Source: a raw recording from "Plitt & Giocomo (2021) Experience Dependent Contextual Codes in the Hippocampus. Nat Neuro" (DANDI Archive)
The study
Head-fixed mice run along virtual linear tracks whose appearance is blended between two extremes (morph 0 and morph 1) while hippocampal CA1 is imaged. 'Rare morph' mice trained largely on the extremes, then saw the whole range; 'frequent morph' mice saw all morphs equally often. It asks how prior experience shapes how CA1 represents position and context.

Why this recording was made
One of many sessions, not chosen for its content. Awake male rare morph mouse R2 (CaMKII-cre), two-photon view of the CA1 pyramidal layer through an implanted cannula; excitatory neurons express GCaMP6f (brighter as calcium rises with firing). Left: fluorescence. Right: same field, rise above each pixel's clip median divided by local noise; active cells are bright spots, fine speckle is noise. 140 frames, 0-44.95 s, about 0.32 s apart (5 raw frames averaged, binned 2x2, rigidly aligned, smoothed over neighbouring frames). Scale not recorded. Laps: 51 (morph 1) to 0.8 s; 52 (0.75) 2.8-14.0 s; 53 (0.25) 15.8-29.8 s; 54 (0.5) 31.4-44.3 s. Rewards: 8.1, 24.5, 39.7 s. Lick bouts: 4.8-9.8, 17.4-25.9, 33.3-41.1 s. Slowest running: about 8-10, 24-26 and 38-40 s.

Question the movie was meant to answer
Which CA1 cells are active, and when, relative to track position, track appearance, running and reward?

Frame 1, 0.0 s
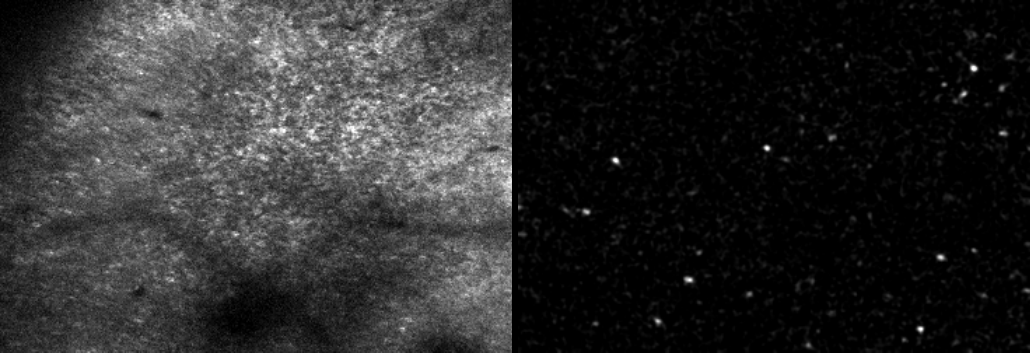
CA1 pyramidal cells are the hippocampus's main output neurons. In other work, many of them act as place cells: CA3 and entorhinal inputs converge on each cell, local inhibition keeps most of them quiet, and a given cell fires in bursts over one stretch of a track. Changing the track's appearance can silence, recruit or shift these cells, which is called remapping. Calcium entering with the spikes makes GCaMP6f brighten, and the signal decays over several hundred milliseconds, so each bright soma reports firing just past as well as present. This mouse has mostly known the two extreme tracks, so the coming blends (0.75, 0.25, 0.5) ask whether CA1 treats each as a familiar context or something in between.

Now the mouse is in the last second of lap 51, on the extreme morph 1. The raw fluorescence shows densely packed labelled somata, with dark patches and bands that are probably vessels or tissue out of focus. Only about eight cells stand well above their own baseline, with a few weaker ones, including a loose group near one edge. They are scattered among silent neighbours, as expected of CA1's sparse code, which has little anatomical order. These may be end-of-track place cells, but a single frame cannot separate position from context or running.

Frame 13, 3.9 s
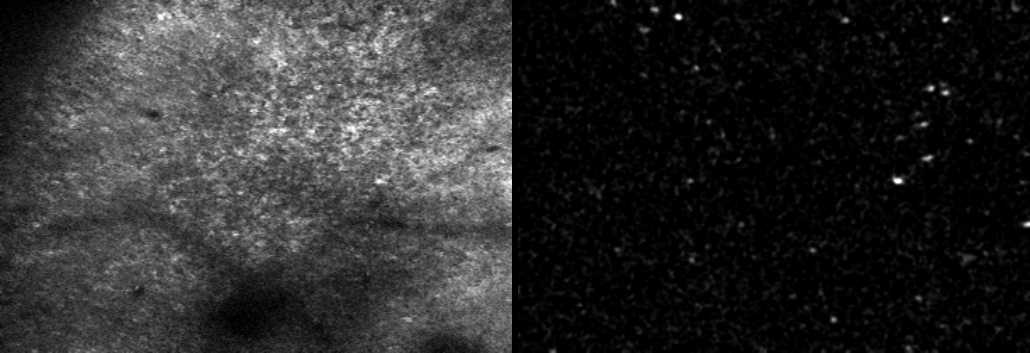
CA1 passes activity from one small set of cells to the next as the mouse finishes lap 51, goes through the gap between laps and starts lap 52 (morph 0.75). None of the brightest cells from the end of lap 51 is still bright now. A couple outlast the first half second, then fade. In the gap other cells take over, so the network does not fall silent between tracks. The most intense is a left-field cell, clear in raw fluorescence: it surges at 1.9 s, about a second after the lap ends, peaks at 2.3 s and is fading by 2.9 s as the new track begins. Leaving the track, the wait itself or running could drive it. Most bright cells last about a second or less, as expected if each fires a brief burst whose GCaMP6f signal then decays.

With lap 52 under way another set appears: a strong top-margin cell that peaks at 3.2 s and is still lit, a weaker one at the right margin, and then a newly bright cell also visible in the raw fluorescence. These are candidate start-of-track place cells, driven perhaps by the new visual cues. Running or the lap transition could also recruit them. If they fire again at the starts of laps 53 and 54, position would be favoured over track appearance.

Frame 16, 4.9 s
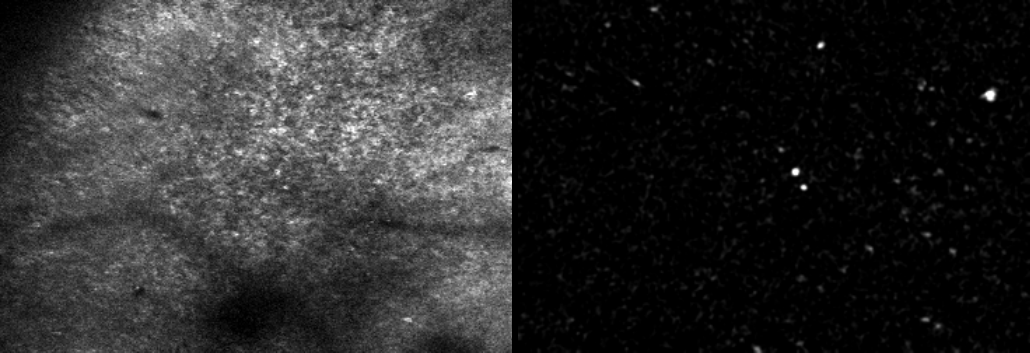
CA1 hands activity over in overlapping steps as the mouse moves through the early part of lap 52 (morph 0.75). The start-of-lap cell that was bright even in raw fluorescence fades over about a second, and the strong cell at the field margin is gone sooner. A cell in the loose group above the first peaks at 4.2-4.5 s, then drops. Another comes on at 4.2 s and is still lit, and from 4.5 s a close pair and a large bright spot rise to dominate by 4.9 s. The large spot is irregular, so it may be two touching somata.

These staggered rises fit successive place fields, each cell being driven and then released as position changes, with GCaMP6f decay stretching the overlap. Licking begins at 4.8 s, well before reward, so the latest cells could instead relate to reward anticipation. They start to brighten slightly earlier, but temporal smoothing makes that lead uncertain. Later laps must separate the two.

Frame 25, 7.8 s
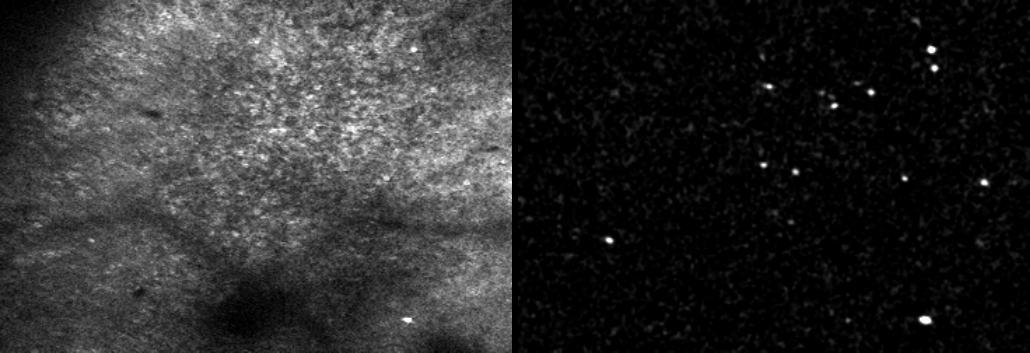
CA1 first continues its sequence, then recruits a larger group just before reward. The large spot and close pair hold through 5.2 s and are almost gone by 5.8 s although licking continues, which argues against licking alone driving them. By 6.5 s another set is rising, and at 6.8-7.1 s five cells scattered through the lower half of the field dominate.

By 7.8 s three of these have faded, but one on the opposite side from the brightest persists. The brightest, faintly active since 4.9 s, has built up over the approach. About nine others have joined, including one conspicuous in raw fluorescence. One member of the earlier close pair has also returned, so it is not tied to a single brief stretch of track.

In other work some CA1 cells fire at a set distance from reward and follow it when it moves, while others keep to one track location (PMC12229899). A single approach cannot separate these, so the group may be goal-related, or simply place cells for roughly 200-260 cm; slowing could also contribute. Reward comes at 8.1 s; frame smoothing could blur in a little of its response.

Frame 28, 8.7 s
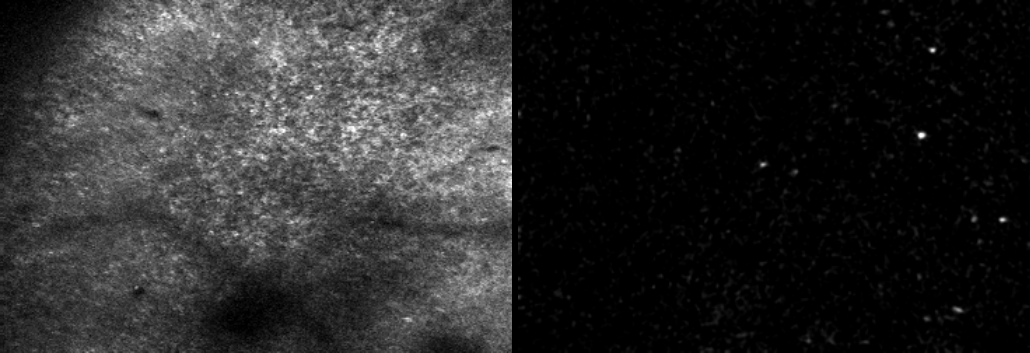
CA1 lets go of most of its reward-approach group as the mouse gets its reward and slows, and a much smaller set takes over. Two approach cells, including the one opposite the brightest, are already dropping by 8.1 s. Most others, including the brightest, sink by 8.4 s, which the raw fluorescence confirms for the brightest. This looks like firing stopping and GCaMP6f decaying. Because some decline starts by reward time, reward itself need not be what ends it.

The cells do not act as one block. One approach cell strengthens through 8.1-8.4 s before fading, and another persists weakly. One newcomer, faint at 8.1 s, is clear by 8.4 s, and a second emerges then and dominates at 8.7 s. These may signal reward, consumption or near-immobility.

Licking continues throughout, so it does not by itself sustain the approach group. Slowing is also unlikely to have recruited it, since the group dissolves as the slowest running begins. Loss of running drive may instead help to end it, because the mouse stays near 265 cm and so has hardly left the place where these cells fired.

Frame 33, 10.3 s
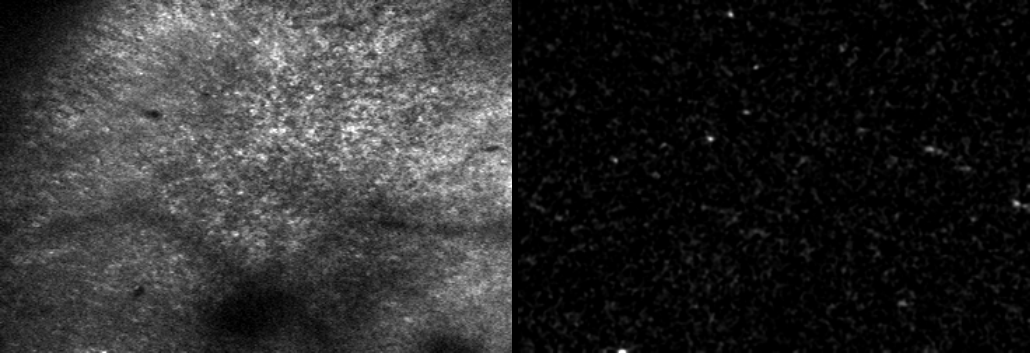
CA1 falls to its quietest state so far while the mouse is nearly stationary after reward, then begins recruiting a new sparse set. The cell that dominated at 8.7 s stays bright at 9.1 s, collapses by 9.4 s and is lost in the noise by 9.7 s, a fall fast enough for firing to have stopped and GCaMP6f to be decaying. Its companions fade alongside it, one lingering weakly to 9.7 s. Licking continues until 9.8 s, so these cells do not simply follow consumption; a brief reward response or the slowing itself fits better.

At 10.0 s different cells appear faintly, and by 10.3 s several are clearer, including one in the upper field and the brightest at the lower margin. This coincides with licking ending and the slowest running giving way. Renewed movement probably restores the theta-paced drive that supports place firing in other work, making these candidate post-reward place cells. The elongated spots are less certain, because tissue motion could contribute.

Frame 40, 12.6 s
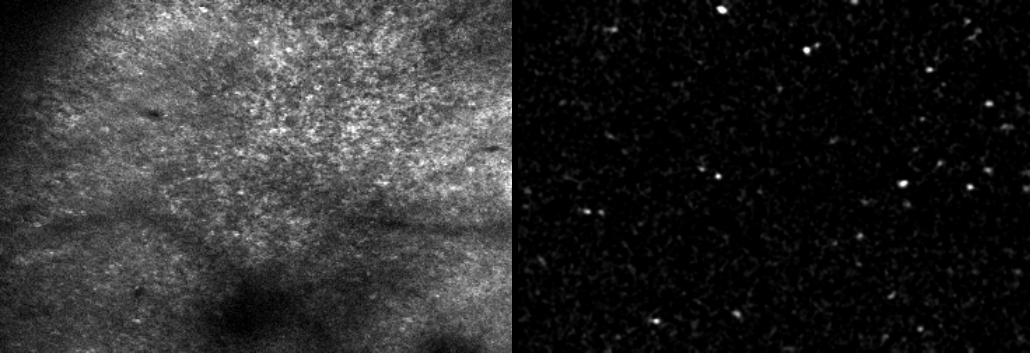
CA1 rebuilds its active population as the mouse leaves the reward stop, first cell by cell, then broadly. The upper-field cell that reappeared at 10.3 s peaks at 10.7 s and fades, while the lower-margin cell lasts to 11.0 s. A new cell is the brightest by then but is gone by 11.6 s, when roughly a dozen others are active across the field.

These cells then turn over in staggered steps. Of two near neighbours, one is strong by 11.6 s and the other only at 12.0 s, and the first also fades first. A top-margin cell, clear in raw fluorescence, stays bright from 11.6 s onward, while another upper cell joins at 12.3 s and more appear by 12.6 s.

Licking has stopped and reward is over, so neither readily explains this second wave. Late-track place fields probably do, with faster running both restoring drive and carrying the mouse through more fields per second. The movie cannot yet separate those two effects.

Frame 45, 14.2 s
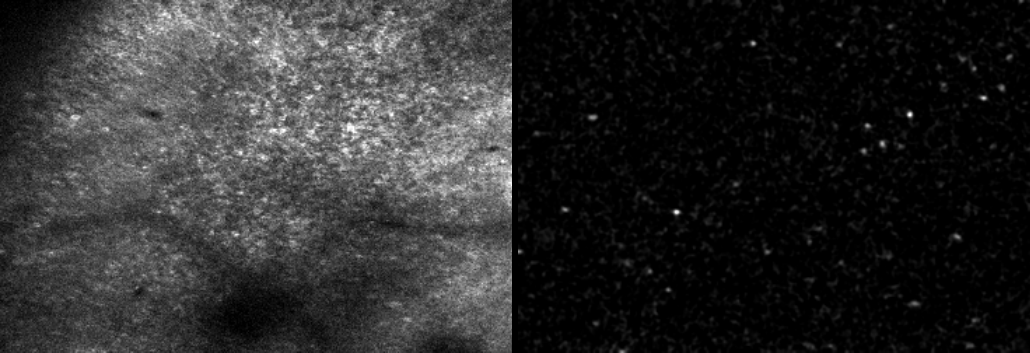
CA1 runs through the last stretch of lap 52 by releasing its broad late-track group and passing activity through a smaller, staggered set. The top-margin cell, active since 11.6 s, has all but gone by 13.3 s, and most of the others bright at 12.6 s fade with it. In the upper field, one cell holds through 13.3 s as its close neighbour rises, peaks at 13.6 s and fades by 14.2 s. Farther along, one cell of a cluster of three peaks at 12.9 s and the other two follow, one of them outlasting the other. Each spot stays in place, so this is a handover between cells, not tissue drift. Their closeness is probably chance, since CA1 place cells show no anatomical clustering of fields in other work (PMC12933062).

Many of these cells are returning. Of 16 strongly active at 13.3-14.2 s, ten had also fired in the last 0.8 s of lap 51, where chance predicts about one. CA1 therefore reuses much of its morph 1 end-of-track population on the 0.75 blend, which favours position over appearance here.

By 14.2 s, just after the lap ends, two cells barely visible at 13.9 s dominate, with a weak cluster nearby. Both also fired soon after lap 51 ended (1.0-2.3 s), so they mark the exit from the track or the early gap.

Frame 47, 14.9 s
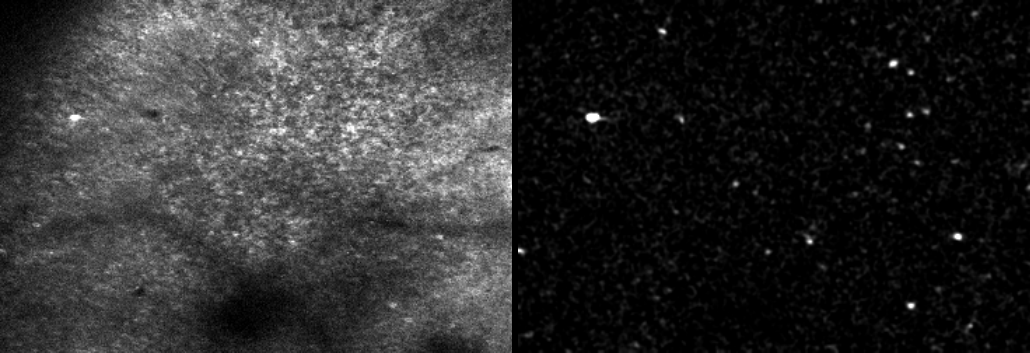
CA1 stays active in the gap between laps, replacing the cells that came on at the lap boundary with a new sparse set. Of the two that dominated at 14.2 s, one is weaker by 14.6 s and almost gone by 14.9 s, while the other holds to 14.6 s and then dims. Neither lasts through the gap, so they probably mark the track's end or the transition itself.

One left-field cell, already faint at 14.2 s, surges by 14.6 s and remains intense at 14.9 s, conspicuous even in raw fluorescence. It is the cell that surged in the gap after lap 51, at 1.9-2.6 s, and it stayed dark throughout lap 52. Such a rapid, large calcium rise suggests a strong spike burst, perhaps driven by a dendritic plateau potential, which this movie cannot show. The faint extension beside it might be a process, or blur.

Two cells in the lower field also strengthen, and an upper pair and a top-margin cell are clear by 14.9 s. About half of this gap's strongly active cells had fired in the previous gap, far more than chance. Reward and licking are long over and running is just as fast on the track, so leaving the track or waiting for the next one is the better explanation for this recurring set.

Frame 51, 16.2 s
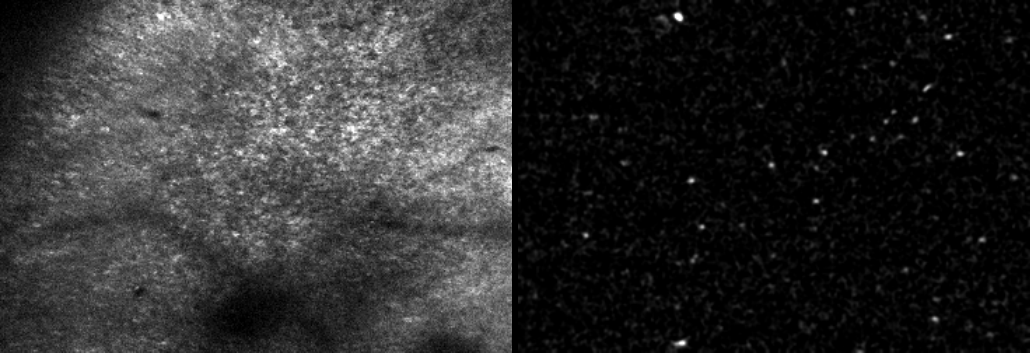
CA1 swaps its gap population for a new, broader set of mostly weaker cells as lap 53 (morph 0.25) begins. The intense gap cell stays bright through 15.5 s, shrinks by 15.8 s and is nearly lost at 16.2 s. Its firing therefore probably stopped before or around the track's start, with GCaMP6f decay carrying the signal on. The two lower-field cells also drop out by 15.8 s, one before the other, so the gap set ends in steps.

Near the top margin, one cell is replaced by a distinct neighbour that appears at 15.8 s and dominates at 16.2 s. This is the top-margin cell that opened lap 52, firing again at about 20 cm. It therefore marks the track's start on both blends, which favours position, or the moment of entry, over appearance. A bottom-margin cell has also brightened, and it did not fire at the start of lap 52, so the two start populations overlap only in part. Another lower-field cell is already faint at 15.5 s, peaks at 15.8 s and is fading by 16.2 s; the new track's appearance may not have triggered it, though frame smoothing blurs that lead.

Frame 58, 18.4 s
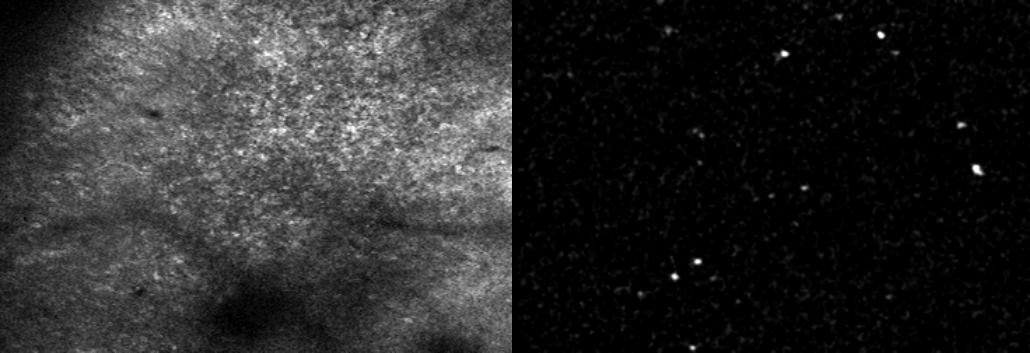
CA1 moves through the early part of lap 53 (morph 0.25) in overlapping steps, so the less familiar blend still evokes an ordered succession of cells. The top-margin start cell fades by 16.8 s, the bottom-margin cell sooner. A cell in the left part of the field rises at 16.5 s, is clear in raw fluorescence at 16.8 s, and fades by 17.8 s. Another near mid-field takes over at 17.5-17.8 s, and two upper-right neighbours fade as a third nearby brightens.

By 18.4 s a lower pair, two upper cells and an intense cell near the right margin dominate. Licking began at 17.4 s and continues, yet the mid-field cell has already gone, so licking does not sustain it; the later cells may still reflect reward anticipation.

These are mostly not the cells that fired here on lap 52. The pair and the intense spot lie elsewhere in the field from those of 4.9 s, and the earlier large spot stays dark. Lap 52's right-margin start cell is also silent. Only the lower member of the earlier pair returns, weakly, at 17.8-18.4 s, near the same position. CA1 thus begins laps 52 and 53 with some shared cells but has switched to a largely different set by about 60 cm, which is remapping rather than one common position code.

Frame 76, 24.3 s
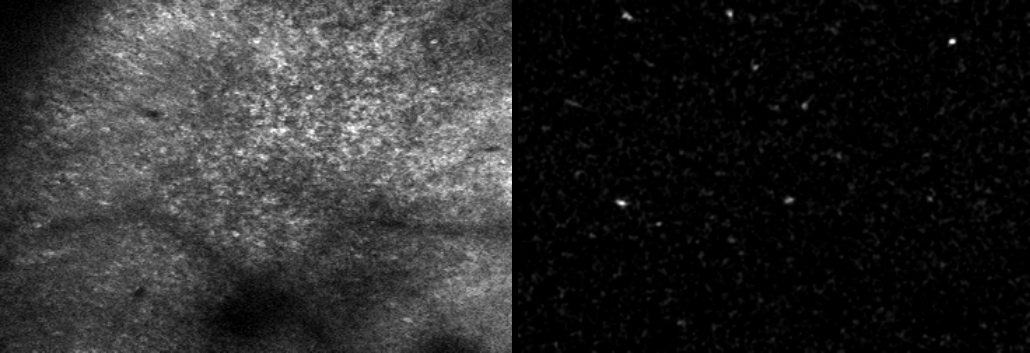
CA1 carries its sequence through the reward approach of lap 53 (morph 0.25) with fewer strongly active cells by the end, and without the large group seen before reward in lap 52. The lower pair and intense right-margin cell have dropped out by 19.4-19.7 s while licking continues, so licking alone does not sustain them. A lower-field cell and an upper-left cell dominate instead, staying bright at 20.4 s, when about a dozen cells are active. Both are gone or faint by 21.3 s, while an upper-right cell outlasts them.

Activity is sparser by 22.3 s, led by a mid-field cell. A cell to its right, faint then, is brightest at 23.3 s beside a second strong mid-field cell. At 24.3 s, just before reward, an upper-right cell clear in raw fluorescence and a left-field cell lead a small set.

Lap 52's approach group has largely remapped. Of its 22 strong cells only two fire over the same stretch here, no more than chance, and its brightest stays dark. Those two keep their places, near 217 and 255-265 cm, although reward is now at 330 cm instead of 267 cm. Slower running also spreads fields out in time and probably weakens drive as reward nears.

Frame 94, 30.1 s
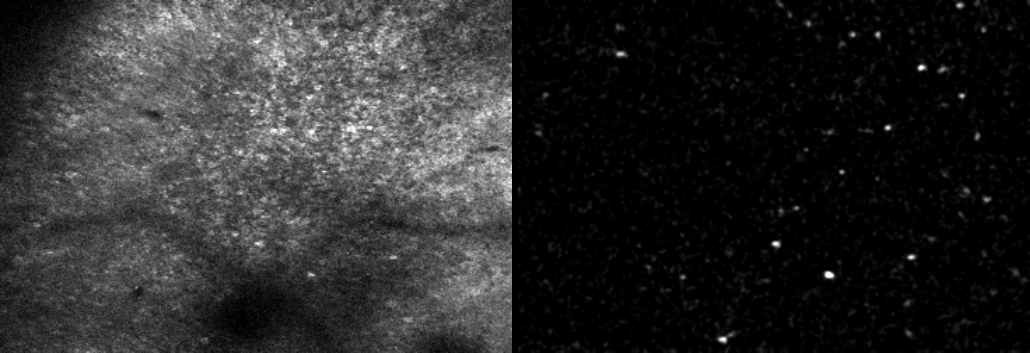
CA1 again falls nearly silent around the reward stop, then recruits a late-track population, repeating lap 52's broad pattern with different cells. The pre-reward cells are gone by 25.2 s although licking continues, so consumption does not sustain them. The stop is at about 320-330 cm, not 265 cm as on lap 52, so low drive at near-immobility, or the reward state, explains the quieting better than a fixed place does. The tissue stays in focus throughout.

Recruitment starts as slow running ends. A left-margin cell is bright at 26.2-26.5 s, while a lower-field cell, faint then, becomes intense from 26.8 to 28.1 s, conspicuous in raw fluorescence, and vanishes by 29.1 s. That duration suggests sustained firing across a place field. In the upper right, one cell strengthens as close neighbours dim, then a different strong group dominates at 29.1 s.

By 30.1 s, just after the lap ends, that group has faded. The now-brightest lower-field cell was already faint at 29.1 s, and another lower-right cell spans the boundary, so leaving the track cannot have started their activity. Lap 52's late and end-of-track cells do not return as a population: only one upper cell fires strongly near the end of both laps. CA1 has therefore remapped on the 0.25 blend here too.

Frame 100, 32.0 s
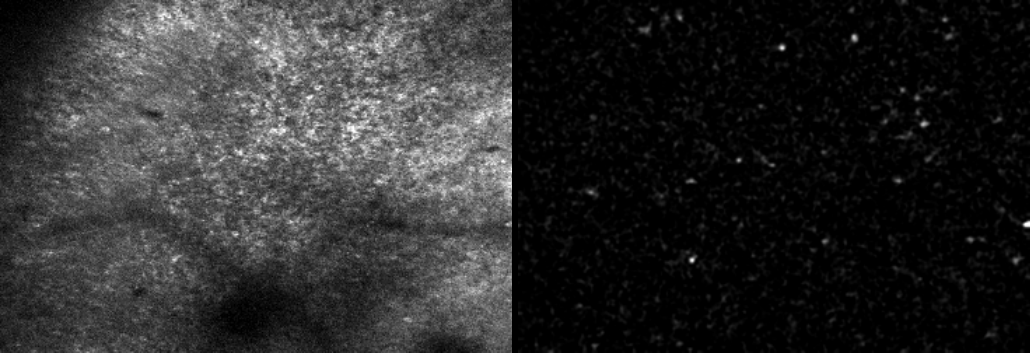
CA1 fills the gap after lap 53 with a fresh sequence, then drops most of it almost together as lap 54 (morph 0.5) begins. The lower-field cell that dominated at 30.1 s is gone by 30.7 s. Two upper-right cells strengthen instead, and by 31.0 s close neighbours are replacing both. The bright spots jump between fixed positions, so this is a handover between cells rather than drift.

A left-field cell surges by 30.7 s, clear in raw fluorescence, and a mid-field cell joins it at 31.0 s. The left-field cell is the intense cell of both earlier gaps, so in three gaps out of three it comes on within about a second of the lap's end and switches off as the next track begins. The early part of this gap instead shares almost nothing with the earlier ones, so the gap population also seems to carry the track just left. The left-field cell and its companions sink by 31.7 s, as expected if the new track's cues withdraw their drive.

By 32.0 s a right-margin cell and a lower-field cell lead a sparse new set. The right-margin cell also fired early on lap 52 but not on lap 53. The top-margin start cell of laps 52 and 53 appears again at 31.4-32.0 s, more weakly.

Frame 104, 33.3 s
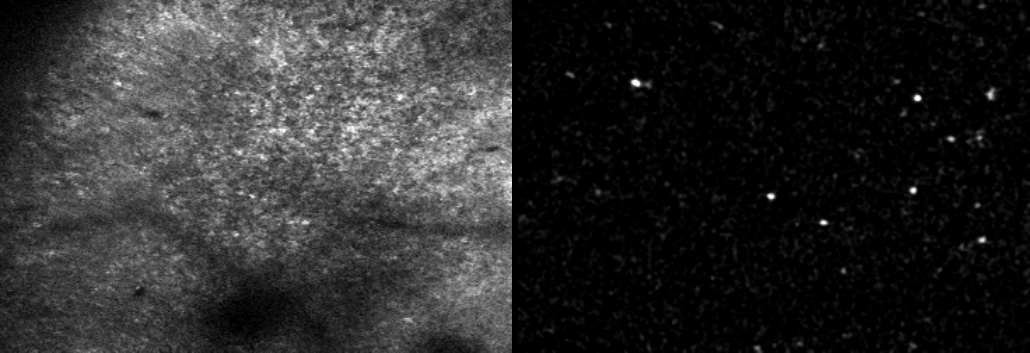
CA1 carries lap 54 (morph 0.5) into its early part through rapid, overlapping handovers, so even the midpoint blend drives an ordered succession of cells. The lower-field cell that led at 32.0 s has nearly faded by 32.3 s, when three upper-right neighbours brighten together. Two of them are faint by 33.0 s, but the middle one stays strong through 33.3 s and shows in raw fluorescence. Such close cells start together yet stop separately, which suggests that each has its own field length. The right-margin cell fades by 33.0 s.

An upper-left cell appears at 33.0 s and surges by 33.3 s, clear in raw fluorescence, as two mid-field cells and two right-field cells strengthen. Licking starts at 33.3 s. The upper-left cell leads it slightly, so anticipation or position could drive the new set better than licking itself, though frame smoothing blurs that lead.

Much of this is lap 52's early population returning. Lap 52's large irregular spot lights again at 33.0-33.6 s, more weakly but near the same place (about 120 cm, against 130 cm). The upper-left cell also fired on lap 52, a little farther along. About half of lap 52's start-of-track cells have fired again, against roughly one in ten by chance. CA1 thus treats the 0.5 blend like the 0.75 one, and not like 0.25, from early in the lap.

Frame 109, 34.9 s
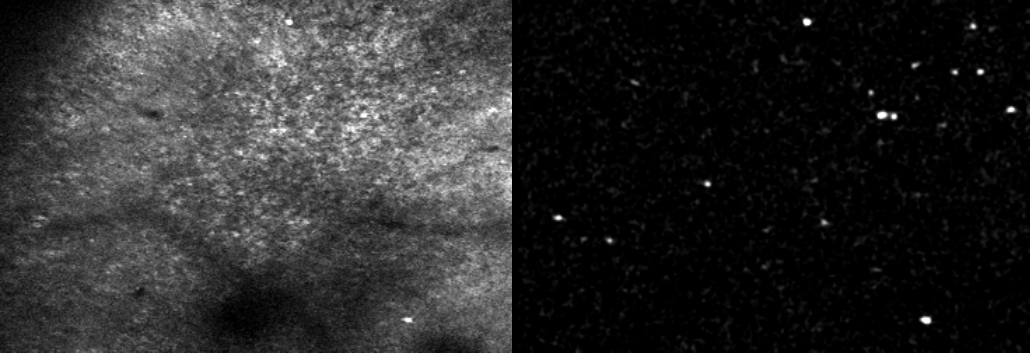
CA1 replaces nearly its whole early-lap set with a larger one over about 1.6 s, while the mouse keeps licking on the midpoint blend (0.5). The cells present at lick onset stop in steps. One mid-field and one right-field cell are gone by 34.0 s, and the upper-right cell is faint by 34.3 s. The other mid-field cell peaks at 33.6-34.0 s and, like the upper-left cell, fades to a trace only by 34.9 s. Since licking goes on, it does not sustain these cells; successive place fields of different lengths fit better.

The newcomers also start in steps. A lower-right cell builds from 34.0 s, a top-margin cell surges by 34.6 s, both clear in raw fluorescence, and a touching upper-right pair dominates by 34.9 s. In the left field, one cell active from 34.0 s gives way to distinct neighbours. The lower-right cell is the one that dominated lap 52's reward approach. It comes on over much the same stretch, from about 160-175 cm, yet reward is now almost 5 s and 150 cm away, and it stayed dark on lap 53. It is therefore better described as a place cell active on the 0.75 and 0.5 blends than as a reward-approach cell. The upper-right pair was almost silent on lap 52, so the two maps are similar rather than identical.

